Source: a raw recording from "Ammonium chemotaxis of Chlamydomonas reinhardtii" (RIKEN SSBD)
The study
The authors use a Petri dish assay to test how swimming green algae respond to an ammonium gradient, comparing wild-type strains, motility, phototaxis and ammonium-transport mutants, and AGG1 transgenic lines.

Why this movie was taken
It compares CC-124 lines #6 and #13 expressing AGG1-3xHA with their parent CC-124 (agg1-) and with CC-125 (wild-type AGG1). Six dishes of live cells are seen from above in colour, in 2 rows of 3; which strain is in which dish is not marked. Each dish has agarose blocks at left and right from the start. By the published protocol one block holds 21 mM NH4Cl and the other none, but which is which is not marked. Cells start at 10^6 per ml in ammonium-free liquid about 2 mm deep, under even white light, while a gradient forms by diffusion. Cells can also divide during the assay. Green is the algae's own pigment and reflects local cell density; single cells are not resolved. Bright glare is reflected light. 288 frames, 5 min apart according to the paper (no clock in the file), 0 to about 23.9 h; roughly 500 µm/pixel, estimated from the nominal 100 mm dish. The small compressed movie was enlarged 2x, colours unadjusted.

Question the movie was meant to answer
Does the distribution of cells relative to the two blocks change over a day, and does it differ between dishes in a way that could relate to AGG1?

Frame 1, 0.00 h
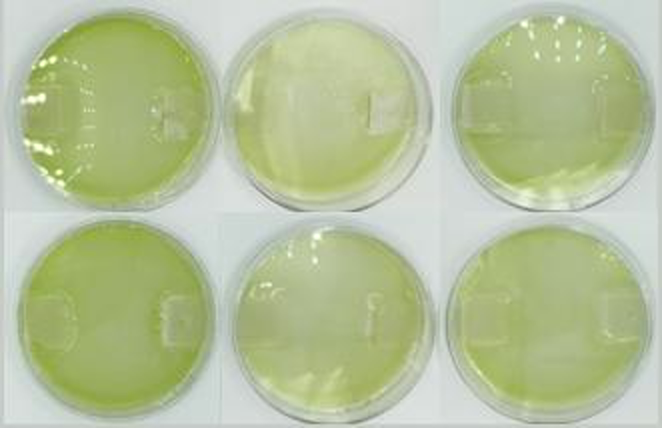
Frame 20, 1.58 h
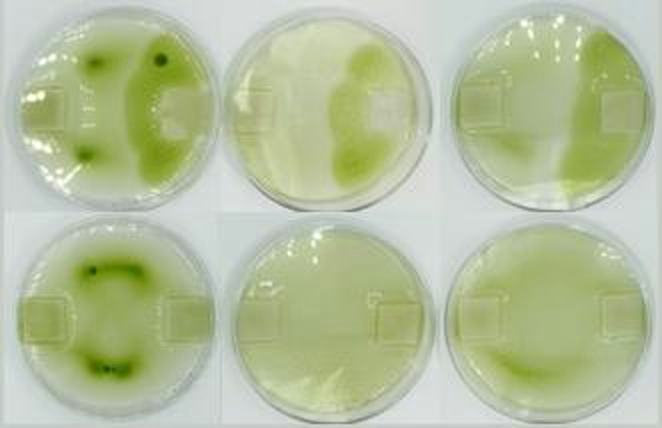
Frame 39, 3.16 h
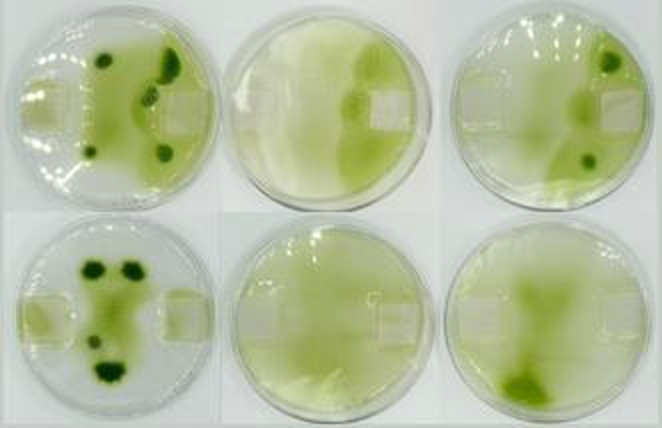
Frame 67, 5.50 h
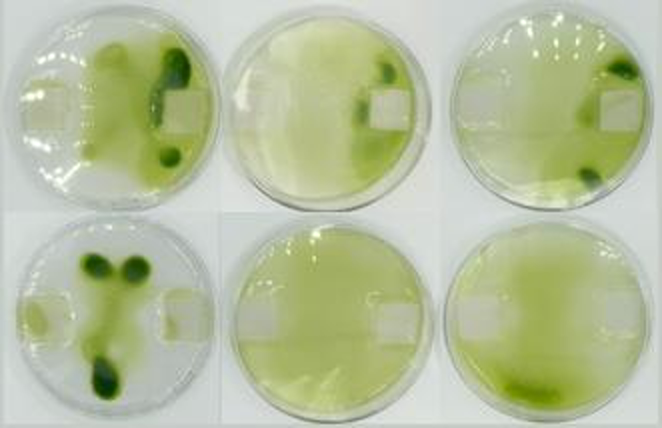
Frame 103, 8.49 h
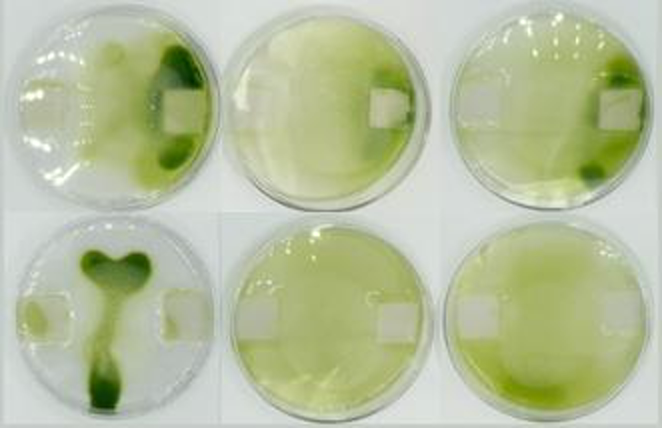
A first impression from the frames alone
Lower-row cells leave both blocks and form a transient band midway between them. Seen: at about 2.7-5.5 h cells form a central column joining upper and lower gatherings in the lower left and lower right dishes, while liquid beside both blocks pales. The lower middle dish is slightly denser centrally. The notes treat these dishes as lacking a block preference, but they may have a symmetric response. Inference: both blocks could be equivalent (for example neither holding ammonium), both could release something weakly repellent, or both could drive matching flow cells that sweep cells to the midline. It follows a brief darkening at both blocks at about 0.6-1.2 h, so the response may change sign.

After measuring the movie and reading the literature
Algae gather midway between two matching agarose blocks
In 3 of 3 dishes whose two agarose blocks behave alike, swimming algae thin out over both blocks after about two hours and gather in a column roughly halfway between them, so this central gathering probably does not need a one-sided ammonium gradient; what drives it is untested.

The tests that would settle the cause cannot be run here: there is no dish key, no dish without blocks, no inert-square control, no rotation and no flow tracer. What follows is a description plus inference.

Algae gather roughly midway between the two agarose blocks in 3 of 3 lower dishes. Relative to the side strips, the centre rises to a log2 ratio of 2.47 (left), 1.46 (right) and 0.51 (middle) at about 3.3-3.5 h; the red channel agrees. The column lies 3-7 pixels left of the midpoint. Density over 6 of 6 lower blocks falls to 0.50-0.72 of its start by 5.5 h.

Several measurements narrow the first reader's account. Strips beside the blocks clear below 0.80 for only 3 of 6 lower blocks, and not at all in the middle dish, which shows a broad swelling. In the left dish the column lasts well beyond 5.5 h. The early darkening is over the blocks, so a switch from attraction to repulsion is not shown. A similar faint midline peak is credible in 1 of 3 upper dishes; in the other two it nearly vanishes in the red channel.

No lower block behaves like the three upper right blocks, where cells amass about 3-fold alongside by 2.7 h. The lower blocks are therefore most likely equivalent and ammonium-free, a no-gradient control row. The density over the blocks supports this only narrowly: 9 of 9 non-attracting blocks end at 0.72 or below and 3 of 3 attracting blocks at 0.75 or above, and the groups overlap earlier in red.

Why cells withdraw is open. Agarose could act by a solute, shading, depth or flow. But the whole rim clears in the lower left dish, and in MovieS1 the side rims clear as early as the liquid beside the blank block. A general edge effect is thus about as likely as a block-specific one. In MovieS1 the dye also reaches mid-gap while the algae gather there, so that movie cannot show gathering ahead of a gradient. A fixed light axis is less likely.

The images sum the liquid depth, and total density is not conserved; magnitudes are approximate, and the middle dish is least secure.

The nearest paper opened, PMC10319813, reports early gathering at the dish centre within an ammonium gradient and calls it a hallmark of collective migration. What remains new is the same gathering in three dishes where neither block attracts. If those are ammonium-free, central gathering alone is not evidence of an ammonium response. The attraction to the source stands. The supplement, which may hold the key, was unavailable.

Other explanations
(a) General boundary effect: cells leave all edges through flow, depth or light, and the blocks only shape the pattern. For: LL rim 0.2-0.4 at top and bottom by frame 25; MovieS1 side rims 0.65 and 0.71 at frame 25 against 0.79 beside the blank block. Against: in LR cells gather at the bottom wall (3.4-fold by frame 45), and the column sits near the block midpoint in 3 of 3 dishes. Probability 0.4.
(b) Fixed light axis in the photo box. For: all columns run vertically and lie slightly left, and CC-124 is negatively phototactic. Against: in MovieS1, blocks at top and bottom, depletion advances along the block axis, though ammonium pulls along it too. Probability 0.1.
(c) Both lower blocks hold ammonium, at a repellent or saturating level. Against: 0 of 6 lower blocks attract like the 3 upper right ones. Not excluded without the key. Probability 0.07.
(d) Self-aggregation alone. For: discrete dark spots in LL. Against: diffuse columns in LR and LM at similar position and time. Probability as sole cause 0.08.
(e) Camera or codec artefact: common colour changes exist but the effect is present in both channels. Below 0.02.
These overlap with the best account; (a) is its main competitor on cause.

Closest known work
Nearest: PMC10319813 (opened), the same movie and assay. Same: cells first gather near the dish centre at about 3-6 h or later. Left as new: the same gathering in 3 dishes where neither block attracts; the paper reports it only for 0/21 mM gradients and reads it as the first step of chemotaxis.
PMC11621555 (opened, passages): lane assay with TAP-N agarose as sink; cells gather at the source and decrease at the sink. The passages read report no two-blank lane; its homogeneous-ammonium test concerns single-cell motility.
PMC8759663 (opened, passages): Enterobacter aggregates form in initially uniform soft agar, move and merge; different organism, no blocks.
PMC5471259 (opened, passages): Chlamydomonas gathers around a local light source; relevant to the light rival, no blocks.
PMC10063821 and PMC5199022 (abstracts only, not opened): localised Euglena bioconvection patterns and light gradients.
Not obtained: the 1981 Sjoblad and Frederikse chemotaxis paper (searched).

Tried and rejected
Duplicate or spliced frames: none. Drift: under 2 px up to frame 67. Blue-only effect: the red channel gives the same ordering and timing in the lower dishes. 'The response changes sign after attraction to both blocks': not shown, since the darkening is over the footprints and neighbouring liquid darkens only in LM. 'All upper dishes share the midline peak': held in 1 of 3 after the red-channel check. 'Block sides clear more than other edges': not true in LL or MovieS1. 'The MovieS1 mid-gap fills before any gradient arrives': dropped; dye at mid-gap rises from about 0.05 to 0.127 by frame 20, as the algae rise to 1.38. Literature searches for blank-agarose repulsion, inorganic-carbon responses, self-generated gradients and assay artefacts gave no matching report.

